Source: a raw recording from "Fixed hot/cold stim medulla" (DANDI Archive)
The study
Live larval zebrafish are imaged while the water flowing past them is warmed and cooled, to ask how neurons of the medulla represent hot and cold. Optical planes are recorded one after another, each during its own run of the same sequence of about 18 min.

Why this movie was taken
It is one plane (index 4) of fish 92 (5 days post fertilisation, nac -/-; Elavl3-H2B:GCaMP6s), aimed at the medulla; neighbouring regions may be included. It was not selected for its content and may be uneventful. The single grey panel shows nuclear GCaMP6s: each small spot is a neuronal nucleus, brighter when active. There are 171 frames, each a 6.3 s average, from 0 to 1068 s; pixels 0.893 µm. Approximate temperatures: 24.5 °C to 31 s; cooled to 18.9 by 79 s; 24.5 from 105 to 139 s; 29.9 at 163 s, 27.8 at 194 s, 32.8 at 220 s; about 32 to 309 s; cooled to 18.4 by 411 s; 18 to 498 s; about 24.8 from 540 to 624 s; 31 from 665 to 735 s; about 25 from 812 to 868 s; about 18.5 from 926 to 972 s; 27.3 at 1007 s, 24.5 at 1052 s, 28.7 at the end. Averaging hides fast events; contrast is fixed; motion and bleaching are uncorrected; orientation may be rotated or mirrored.

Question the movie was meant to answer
Does nuclear fluorescence change with water temperature or its direction of change, and if so, in which cells and when?

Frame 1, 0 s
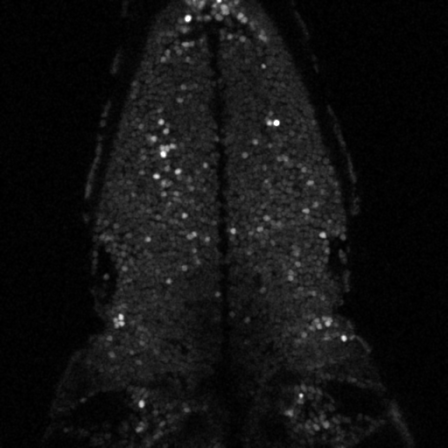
The plane cuts through the hindbrain of a 5-day-old larva: two halves packed with small neuronal nuclei, separated by a dark midline nearly free of labelled nuclei. The tissue narrows toward what is probably the spinal cord and widens at the other end, probably toward the anterior hindbrain, where darker, nucleus-poor patches may be neuropil. Because H2B holds GCaMP6s in the nucleus, each spot reports one cell's calcium after firing has raised it, slowly and without axons or dendrites.

In larval zebrafish, other work shows that trigeminal and other somatosensory neurons detect skin temperature and carry heat and cold signals into the hindbrain, where circuits transform them and shape swimming. The alternating warming and cooling can separate cells that follow absolute temperature from those that respond to its change.

At the 24.5 °C baseline, most neurons are uniformly dim, suggesting low calcium, while a scattered minority is bright. These include a loose cluster in one half, a pair at a similar level in the other, and groups near both lateral edges at the wider end. Such brightness could mean ongoing activity, high resting calcium or strong expression; one frame cannot tell, and nothing here can yet be linked to temperature.

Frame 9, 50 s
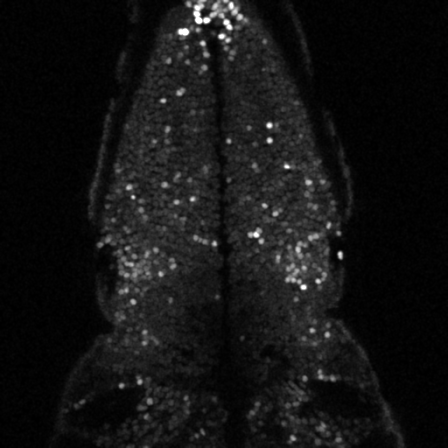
Two groups of hindbrain neurons, mirror-paired at the lateral edges beside the dark pockets, have switched on as cooling began. Both are nearly quiet at 31 s, apart from a faint hint on one side, but many of their nuclei are brighter by 44 s and more so by 50 s, as H2B-GCaMP6s reports calcium building up. The timing and bilateral symmetry suggest a shared cold drive, probably relayed from somatosensory afferents, although a motor response or flow change could also contribute. Temperature is still falling, so cells tracking cooling cannot yet be separated from cells tracking cold itself.

Neurons at the narrow end also brighten, but this began before cooling and grew further during it, so only the later part could be thermal.

The loose one-sided cluster from the first note faded by 19 s, at stable temperature, while the tissue outline also changed. A shift in the optical plane probably explains much of that turnover; the row of nuclei by the midline also appeared then, and has since stayed on.

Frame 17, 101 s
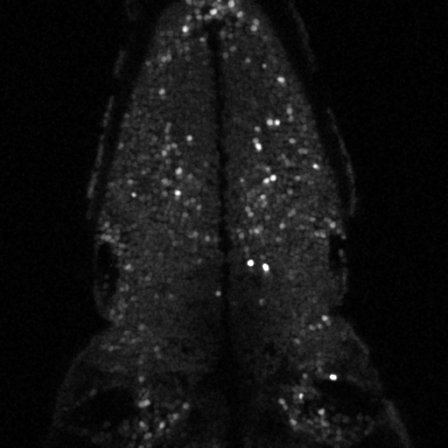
During cooling to about 19 °C, hindbrain neurons kept their calcium high and more were recruited. Both lateral groups stayed bright through 82 s, with some nuclei dimming and others brightening. Narrow-end neurons brightened and spread toward the wider hindbrain, while scattered nuclei in longitudinal columns flanking the midline rose steadily from 69 to 82 s, more clearly in one half. This gradual build-up suggests accumulating cold drive, perhaps including premotor neurons active in swimming, though behaviour is not shown.

Between 82 and 94 s, as the water rewarmed, the lateral groups nearly vanished. However, the midline row was lost, two very bright nuclei appeared and the tissue outline changed together, so the optical plane probably shifted again. Those losses and gains are therefore not clean responses to warming. Better evidence comes from 94 to 101 s, when the same narrow-end and column nuclei dim in a stable view, consistent with cold-driven calcium decaying. The very bright pair stays lit, so its activity cannot be tied to temperature.

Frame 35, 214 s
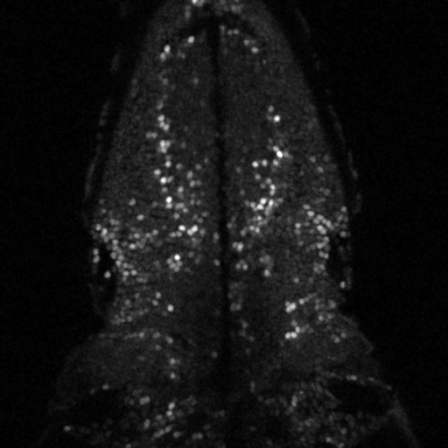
Many column neurons in both halves fire almost together at 107 s, just as the water regains 24.5 °C after the first cooling, and most have faded by 113 s. The narrow-end tip and wider end do not join, and the very bright near-midline pair stays in view, so calcium entry is likelier than a plane shift. A network burst, perhaps with swimming or a struggle, fits; rebound after rewarming is also possible, and behaviour is not shown. At a steady 24.5 °C, from 119 to 138 s, most column nuclei are dim and the narrow-end tip is back near its starting level, well below its cold peak, consistent with decayed cold drive.

Warming then appears to recruit neurons on both sides, although the plane moves during the strongest response. By 151–157 s some column nuclei in one half and cells at the pocket edges brighten, in a view already starting to drift. By 163–182 s both columns and the pocket edges are bright in a clearly different view. They weaken at 188–195 s, after slight cooling, as the earlier view partly returns, then strengthen again by 214 s near the hottest point. This suggests heat drive, but the plane probably shifts with heat and swaps cells in and out, so the stronger second response is not proof of graded coding.

The heat-active lateral cells hug the pocket edges, whereas the region of the cold-driven cluster stays close to baseline. Heat and cold therefore probably drive largely different lateral cells, although the shifted plane leaves this unproven.

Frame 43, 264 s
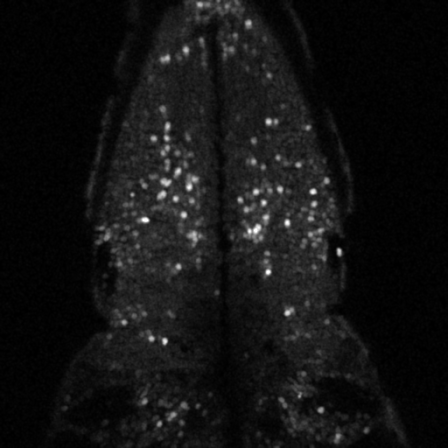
The hindbrain keeps many neurons active through sustained heat near 32 °C, but which neurons are bright changes markedly. The columns on both sides still hold bright nuclei at 264 s, more than 40 s after the peak, so heat drive probably persists rather than merely marking the warming step. Whether single cells hold their calcium is less clear, because the plane slides through the tissue from 220 to 245 s.

Both lateral groups weaken after 220 s, and the paired clusters beside the midline sharpen by 232–239 s, then shrink to a few nuclei by 245 s. Adaptation to steady heat could explain the lateral decline, but those losses coincide with the shift, so cells leaving the plane are at least as likely.

From 245 s the same nuclei can be followed. Several column cells stay bright, and between 258 and 264 s compact groups near the midline brighten in both halves without any new warming. This late rise probably reflects a burst of shared network or swim-related activity, although behaviour is not recorded here.

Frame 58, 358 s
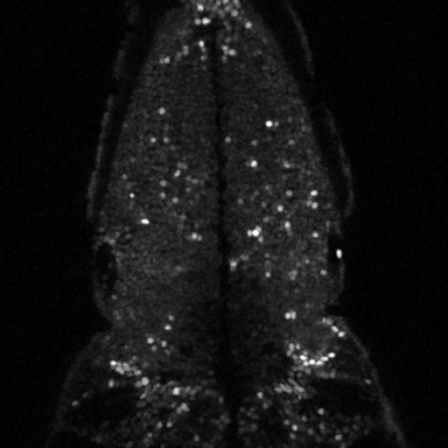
Cooling from about 32 °C removes the hindbrain's heat drive. Both columns and the cells hugging the pocket edges stay active through 295–314 s, around the end of the hot plateau, then many column cells fade and the pocket-edge cells nearly vanish by 327–339 s. The view at 327–339 s closely matches 264–276 s, so calcium falling as firing drops is the better explanation than lost cells. The pocket-edge cells' strong signal at 295 s also weakens the earlier idea that they adapted to steady heat, although the plane slid at that moment.

Between 339 and 358 s, at roughly 25 °C and falling, mirror-paired arcs of neurons at the wider end, perhaps in the cerebellum, light up. Since this is near the baseline temperature, they may respond to cooling rather than cold. However, surrounding nuclei and neuropil borders change too, so a plane shift could have exposed them, even though several bright landmark nuclei persist. The narrow-end tip is slightly brighter from 295 s, when the plane slid, and then changes little to 358 s, so it shows no clear thermal response yet.

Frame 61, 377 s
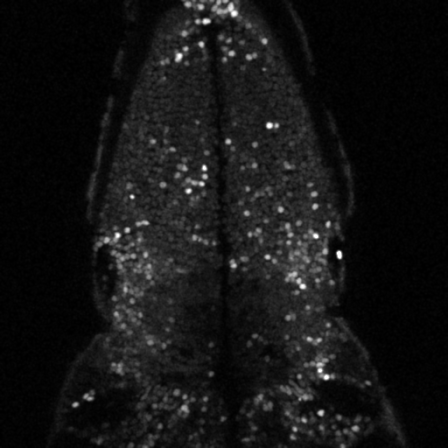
Both lateral hindbrain groups beside the dark pockets switch back on as the water cools below baseline. They are near quiet at 358 s, faintly raised at 364 s and clearly brighter by 371–377 s, as nuclear calcium accumulates. Persistent landmark nuclei and a steady tissue outline make recruitment likelier than a plane shift, though small drift may contribute to individual cells.

By interpolation, these groups stayed almost quiet while water cooled from about 32 to 25 °C, then rose near 24–23 °C, much as in the first cooling. That favours a cold threshold over a response to cooling itself, although lag could also delay the rise. The recruited cells lie mostly medial to the pocket-edge cells that were active in heat, and their region stayed near baseline through the hot plateau. Largely separate hot- and cold-driven lateral populations are therefore likelier than one intermingled group.

The wider-end arcs fade by 377 s although cooling continues, so the earlier cooling idea could hold only as a transient. One half's midline cluster turns on at 364 s without a matching partner, perhaps from network activity. Narrow-end neurons start to brighten from 371 s.

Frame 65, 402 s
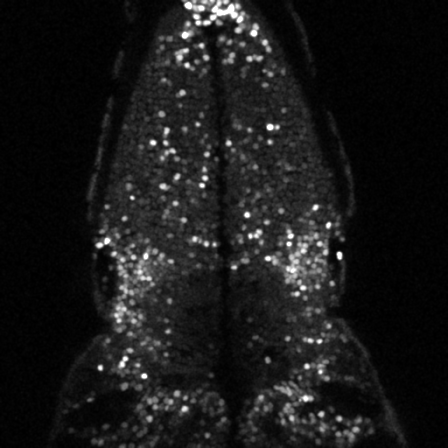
The deepening cold, about 23 falling to 20 °C by interpolation, is recruiting more hindbrain neurons and driving up calcium in those already active. Both lateral groups fill in and brighten from 377 to 402 s, narrow-end neurons intensify and spread along both halves, and scattered column nuclei flanking the midline join, most clearly by 402 s. This repeats the pattern of the first cooling, which strengthens the case for a cold drive spreading from lateral regions into columns, perhaps including premotor cells. The growth could mean graded coding, staggered thresholds or simply H2B-GCaMP6s accumulating; steady cold should help separate these.

Between 383 and 390 s some isolated nuclei swap at the wider end and the one-sided midline cluster thins, so a small plane shift probably contributes there. From 390 s the landmarks hold, yet lateral, column and narrow-end cells still brighten, making calcium entry the likelier cause. The narrow-end neurons, almost unchanged from 295 to 364 s, now rise steeply as the cold deepens, which supports a cold drive onto them.

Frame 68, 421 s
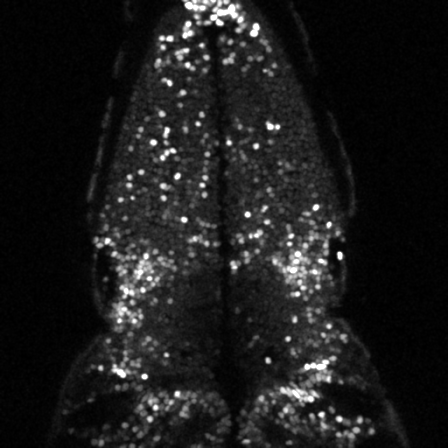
As the water reaches about 18 °C and levels off, hindbrain neurons keep their cold-evoked calcium and some gain more. Both lateral groups remain densely lit at 421 s, while column nuclei in one half brighten and multiply. Sustained cold drive would explain this, but about 10 s at the plateau is too short to rule out a response to cooling that outlasts it through slow nuclear calcium decay.

Narrow-end neurons now diverge: more become bright in the half with the fuller column, while several in the other half dim by 415–421 s. Lateralised swim-related activity is possible, but isolated nuclei swap in the lateral and wider regions between 408 and 415 s, so a slight shift or tilt of the plane probably contributes.

Toward the wider end, bands of neurons brighten in both halves, more strongly in one and most clearly by 421 s. They include the region of the mirror-paired arcs, which is now brighter than at 358 s, so the arcs were not simply a passing response to the start of cooling. Nuclei there were already visible at 402 s, and landmarks hold from 415 s, so late cold recruitment is plausible, perhaps near the cerebellum.

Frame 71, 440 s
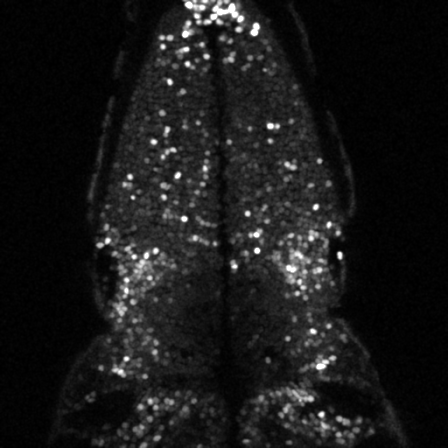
Steady cold near 18 °C still holds both lateral hindbrain groups active, about 30 s after cooling ended, although their strongest nuclei weaken, especially from 433 s. The neighbouring pocket-edge cells lost most of their heat signal within about 25 s (314–339 s), so nuclear calcium here can fall faster than this, and calcium lingering after the cooling step is a less likely sole explanation. Continued cold drive with partial adaptation fits better.

Column neurons fade more clearly: many in the fuller half dim step by step from 421 to 440 s, as do scattered narrow-end neurons below the still-bright tip. This may mean that downstream, perhaps premotor, cells adapt sooner or that swimming subsides, though behaviour is not shown.

The wider-end bands also dim, so the earlier late cold recruitment looks transient at best. However, between 427 and 433 s isolated nuclei appear beside the midline and in the other column while lateral nuclei swap. Landmarks persist, so a slight plane shift probably exaggerates the losses.

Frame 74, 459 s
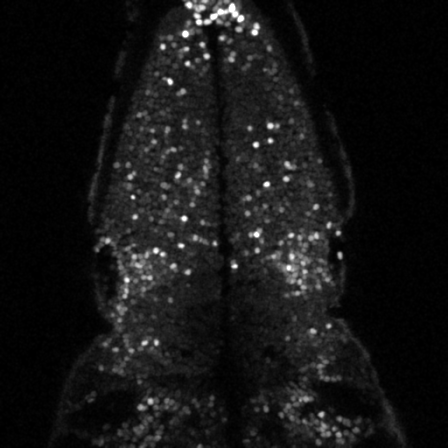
The lateral hindbrain groups are still active almost 50 s after cooling ended, but their calcium keeps slipping under steady cold near 18 °C. They change little from 440 to 446 s, then weaken by 452 and again by 459 s, while many nuclei stay above the near-quiet state seen at 358 s. This supports sustained cold drive with partial adaptation, and makes a response to the cooling step alone less likely.

The drop is not purely physiological. Between 446 and 452 s a bright pair toward the wider end is lost, while new nuclei appear beside one lateral group. The midline row persists, so a slight plane shift or tilt probably swaps some cells.

From 452 to 459 s the lateral groups dim in a better-matched view, while a few of those newcomers and several column nuclei in the sparser half brighten. Adaptation is therefore not uniform: these may be late-recruited or spontaneously active cells, although continued drift could also reveal them. The narrow-end tip stays bright, and the wider-end bands fade further.

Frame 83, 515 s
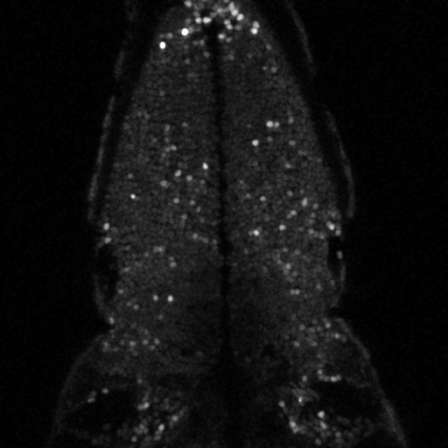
The lateral hindbrain groups beside the dark pockets lose most of their cold-evoked calcium as the water starts to rewarm. They weaken only gradually through steady cold, remaining recognisable on both sides at 503 s, then nearly vanish by 515 s. This supports sustained, partly adapting cold drive, withdrawn on warming, and makes the similar loss at 82–94 s more credible as a response.

By interpolation the water is only about 20 °C at 515 s, colder than when these cells switched on. A simple cold threshold, as suggested at 377 s, is therefore not enough: adaptation or inhibition by warming may help silence them. However, the midline row persists but is fainter, and new nuclei appear beside the lateral edges and columns, so a plane shift probably exaggerates the loss.

Earlier, compact column groups near the midline brightened at 465–477 s and faded by 490 s under steady cold, probably reflecting a network or swim-related burst, though behaviour is not shown. Scattered narrow-end neurons also dim by 515 s, while the tip stays active.

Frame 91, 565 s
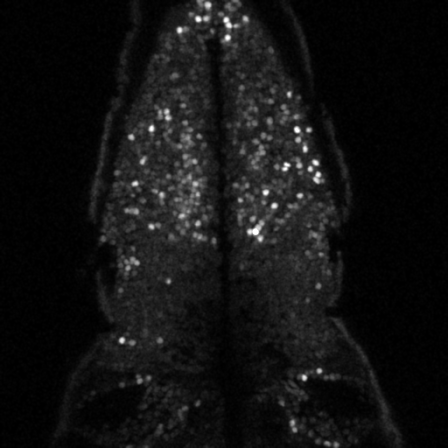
Neurons across much of the medulla have fired almost together, in both halves, although the water has been steady near 24.8 °C since 540 s. Through 540–559 s the columns are mostly quiet; by 565 s many nuclei are bright from just behind the narrow-end tip to the level of the midline row, while the wider end stays dim. The midline row, narrow-end tip and bright wider-end pair persist, so calcium entry is far likelier than a plane shift. This closely resembles the burst at 107 s in extent and suddenness. Both followed a return from about 18 °C to 24.5 °C, within seconds then and about 25 s after rewarming ended now. A network burst, perhaps a swim or struggle, fits; it may be spontaneous or a delayed rebound from cold, and behaviour is not shown. A few column nuclei in one half brightened by 559 s and may belong to its onset.

The columns therefore do not need a concurrent temperature change to activate, which weakens their earlier reading as simply heat- or cold-driven.

During late rewarming, scattered edge neurons brightened at 521 s, then faded by 534 s as wider-end nuclei also disappeared, probably with a plane shift. A small lateral group beside one dark pocket then strengthens through 559 s at stable temperature, so lateral activity is not purely thermal either.

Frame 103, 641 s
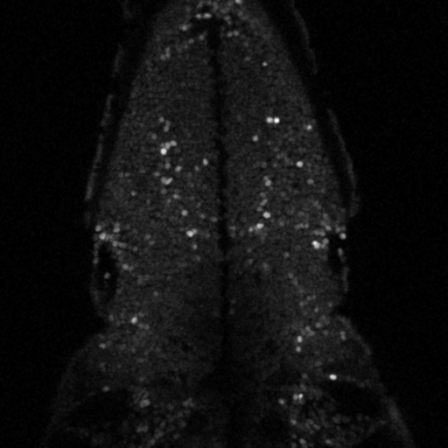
The medulla-wide burst was brief: most column neurons lose their calcium between 565 and 578 s at a steady 24.8 °C, while the midline row, a compact four-cell cluster opposite it and the narrow-end tip stay lit. This fits a transient network event, perhaps with swimming. Nuclear calcium can therefore fall within about 13 s, which strengthens the view that lateral cells lit for tens of seconds in steady cold were still being driven, although decay may differ between cells.

From 591 to 616 s only scattered column cells vary, partly as the plane wavers. At 628 s many column nuclei in both halves rise modestly with the midline row in view. Warming had only just begun (about 25 °C by interpolation), so a weaker spontaneous burst is as plausible as heat drive.

By 641 s, near 27 °C, other column nuclei are bright on both sides, but the midline row and four-cell cluster are gone and the tip looks different. As in the first heating, a plane shift probably accompanies warming, so these cells cannot be called heat-recruited.

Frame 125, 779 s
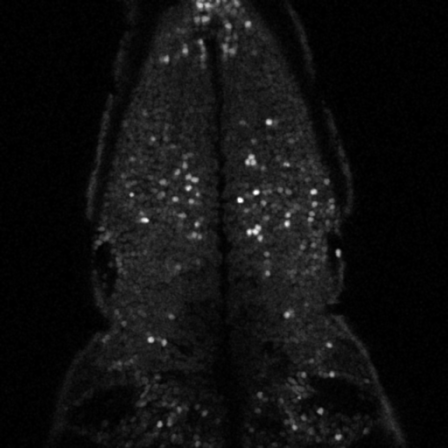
Heat near 31 °C probably recruits the hindbrain on both sides, but its cells do not hold their calcium equally. By 666 s, both columns, the cells hugging the pocket edges and paired groups toward the wider end are bright, though the plane is displaced. At 685 s a bright landmark pair has returned much as at 641 s, and columns and pocket-edge cells are stronger than then. Calcium entry is therefore supported, but the two views match only in part.

The pocket-edge cells then fade under steady heat, from 685 to 710 s, as the plane slides again. When a more heat-like view returns at 722–729 s they recover only partly, and they stay weaker at 735 s. Some adaptation to heat, doubted at 358 s, is possible, but much of the drop is probably cells leaving the plane. The cold-driven lateral cluster shows no comparable rise in this heat. Many column cells remain active, so their heat drive probably lasts longer.

During cooling, column cells in one half dim from 710 to 779 s in similar views, consistent with waning heat drive. A compact near-midline cluster and the narrow-end neurons, which brightened by 735 s, persist, probably reflecting other network activity.

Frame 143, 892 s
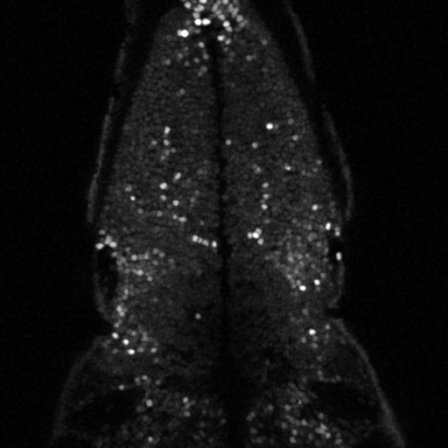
Cooling below baseline again recruits both lateral hindbrain groups, now in a better-matched view. They are weak at 854 s, slightly raised by 873 s and clearly brighter, with more active cells, by 892 s (about 22 °C by interpolation). The midline row and four-cell cluster persist from 836 s, so calcium entry is likelier than a plane shift. Only a slight rise, mainly in one half, accompanied cooling from 28 to 25 °C, so cooling alone seems a weak drive. Together with the silence during rewarming at 515 s, this favours drive that depends on cool temperature but is cut when the water starts to warm.

Earlier, column cells in one half faded between 792 and 817 s, consistent with lost heat drive. At 823 s many column and lateral-edge nuclei then brightened briefly, mostly in that same half, and most were dim again by 829 s at a steady 25 °C. This resembles a weaker, one-sided version of the earlier bursts, perhaps with a turn or swim. The midline row reappeared faintly at 817 s and sharpened by 836 s, so the plane was probably sliding back as heat ended, exaggerating the other losses.

Narrow-end neurons brighten by 854 s at steady 25 °C and intensify through 892 s, again suggesting that cold adds to ongoing activity. Some column nuclei also brighten by 892 s.

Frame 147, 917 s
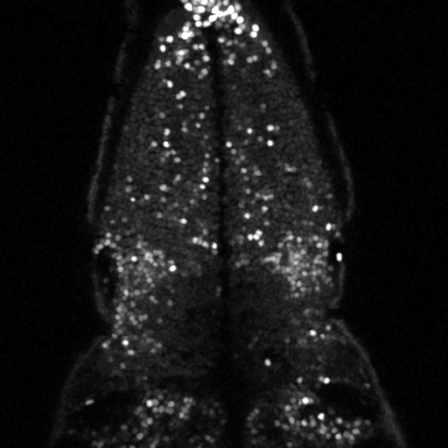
The falling water temperature, about 22 to 19 °C by interpolation, is driving a third, spreading wave of cold recruitment in the hindbrain. The lateral groups, already raised at 892 s, brighten and fill in on both sides by 905 s. Narrow-end neurons then intensify and spread along both halves, while column neurons close to the midline switch on mainly from 905 to 917 s. The midline row and four-cell cluster stay in place throughout, so calcium entry is the main cause, although a few isolated nuclei swap toward the wider end and suggest slight drift.

This order, lateral first and columns later, repeats both earlier coolings. Unlike the abrupt burst at 565 s, columns build up over several frames alongside the lateral groups, which restores some weight to a cold-linked drive, perhaps reaching premotor cells; slow nuclear calcium could also stagger the onsets.

The bands nearest the wider end brighten in both halves by 911–917 s, as in the second cooling but less strongly, making their cold recruitment more credible. The mirror-paired arcs beside them stay almost dim this time, so cold alone does not reliably recruit those cells.

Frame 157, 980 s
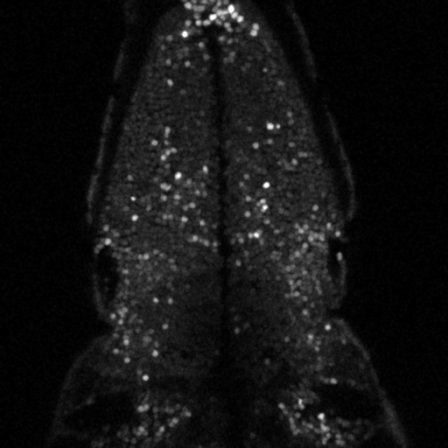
The lateral hindbrain groups hold much of their cold-evoked calcium through the 18.5 °C plateau, then drop sharply as rewarming begins. They peak at 930–936 s, lose about a third of their rise by 949 s, and then stay level and densely lit on both sides through 974 s. The view hardly changes over this time, so the early loss is probably partial adaptation, and the level that follows fits sustained cold drive.

Scattered neurons behind the narrow-end tip fade step by step over the same plateau while the tip stays bright, so their drive probably adapts more.

By 980 s, with the water only near 19 °C, both lateral groups have lost about half of the remaining signal, at a temperature well below where they began rising. This repeats 515 s and supports silencing by warming, perhaps through inhibition or withdrawal of cold drive. However, the midline row, four-cell cluster and tip also dim, and other nuclei swap, so a plane shift probably exaggerates the loss.

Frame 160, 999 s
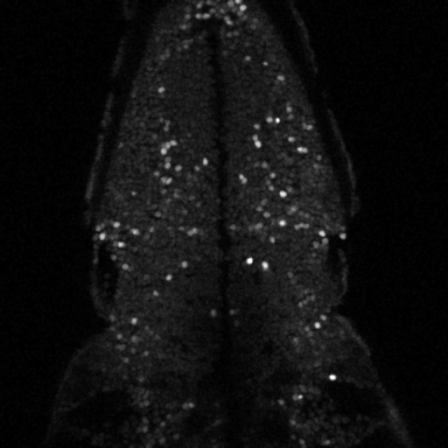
Rewarming leaves the hindbrain's lateral groups nearly quiet by 993–999 s, as the water passes about 23–25 °C by interpolation. Their cold-evoked calcium has already dropped by about half at 980 s and sinks further at 986 s, consistent with withdrawn cold drive. However, the midline row and four-cell cluster are lost by 986 s, and new nuclei appear beside the pockets and in the columns, so the plane has shifted and much of this loss could be cells leaving it.

Between 993 and 999 s many column landmarks match, and the dimmer column neurons between them fade while the brightest stay lit. This better supports decaying calcium, and shows no broad warming-evoked recruitment yet.

A pair near the midline, faint at 993 s, is very bright by 999 s. It resembles the pair seen during the first rewarming, so warming probably moves similar tissue into view each time, although activity could add to its brightness. The narrow-end tip and wider-end groups dim too, with the same caveat.

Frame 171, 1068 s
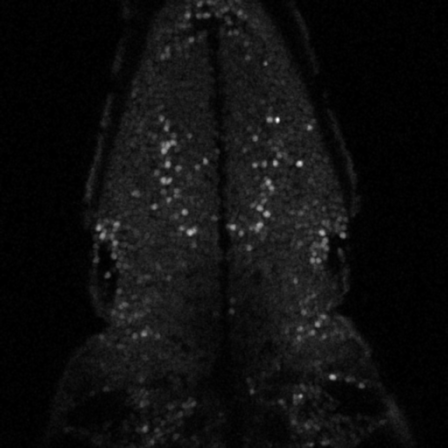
Hindbrain neurons in both halves look more active during the final warming, from 24.5 °C at 1052 s to 28.7 °C, but a moving plane again limits the claim. By 1068 s both columns and the cells hugging the pocket edges are brighter than at 1055 s. The dimmed narrow-end tip and several swapped landmarks show that much of this change could be cells entering the plane, some of them the cells seen at 999 s. Compared with 999 s, in a partly similar view at about 25 °C, the pocket-edge cells are only modestly brighter, mainly in one half, so a heat drive is possible but small here.

The brief warming to about 27 °C recruits few column cells: the columns are similarly dim at 1011 and 1055 s, although these views match only in part. Heat drive may therefore need higher temperature, longer exposure or faster warming.

Pocket-edge and lateral cells brighten at 1024–1043 s during mild cooling above baseline, and a little of this remains at 1055 s. The plane moves at the same time, so this is weak evidence for a response to cooling above the cool range; ongoing activity is an alternative.

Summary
In larval zebrafish, other work shows that somatosensory afferents carry skin temperature into the hindbrain. Here, bilateral groups of neurons just medial to the lateral pockets accumulate nuclear calcium during every cooling below baseline (44–57, 371–415 and 873–936 s), in much the same places each time. Column and narrow-end neurons join or intensify later, probably through shared network or premotor circuits. The lateral groups adapt only partly in sustained cold (421–503 and 936–974 s), then lose most of their signal early in rewarming (82–94, 503–515 and 974–986 s). Other planes of this fish and a second fish also brighten most in all three coolings.

Heat also raises activity in the columns and in cells hugging the pocket edges (163–232, around 295 and 653–685 s), and this fades during cooling. The cold-driven lateral region stays near baseline at the same times, so heat and cold probably use largely different lateral cells. The plane moves with heat, however, which inflates these responses; the pocket-edge brightness at 1068 s is only slightly above that at 999 s, near 25 °C, and is weak evidence on its own. Columns also burst at 107 and 565 s with the water near 24.5 °C.

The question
The movie answers it partly. Nuclear calcium does follow temperature. The strongest case is cold recruitment of lateral neurons in well-matched views (358–377 and 854–911 s), still visible after about 90 s of steady cold at 503 s. Their silencing on rewarming, at temperatures colder than their onset, suggests that they combine cold level, direction of change and recent history. Heat responses are likely but less cleanly assigned to cells: pocket-edge cells at 264–289 s (32 °C), compared with 346 s (27 °C) in a fairly similar view, and 685 s, compared with 641 s, support them best. Plane shifts accompanying temperature changes, slow nuclear calcium and network bursts prevent confident single-cell tuning. A pure direction-of-change cell is not established.

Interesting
1. Many medullary neurons fire nearly together at 107 s and again at 565 s, each time after rewarming from the cold, and most fade within about 13 s. A neighbouring plane of the same fish shows similar bursts at 119 and 572 s of its own run, though a third plane does not. This could be a swim or struggle released by rebound from cold rather than purely spontaneous firing. I am confident of the bursts, less so of their cause. Tail recording with faster imaging, over many rewarmings, would test it.

2. Mirror-paired arcs at the wider end, perhaps cerebellar, light up by 358 s, weaken by 377 s, and their region is brighter still at 415–427 s before fading in steady cold. They are quiet at 779 s in a fairly similar view and stay almost dim in the first and third coolings. They may signal long cooling from heat, or movement; confidence is moderate for activity, low for meaning. Varying cooling depth and rate in registered volumes, with tail tracking, would separate these.

3. Rewarming quietens lateral cells while the water is still cold, at about 20 °C by 515 s and near 19 °C by 980 s. Warming-driven inhibition could sharpen the end of cold signals. Receptors could also do it: in fly larvae, cold-sensing neurons peak during fast cooling, settle to a steady rate, and mostly fall silent on rewarming (PMC9358291). Confidence is moderate because the plane also shifted. Small warm steps from cold, with volumetric imaging and glycine or GABA receptor block, could test it.

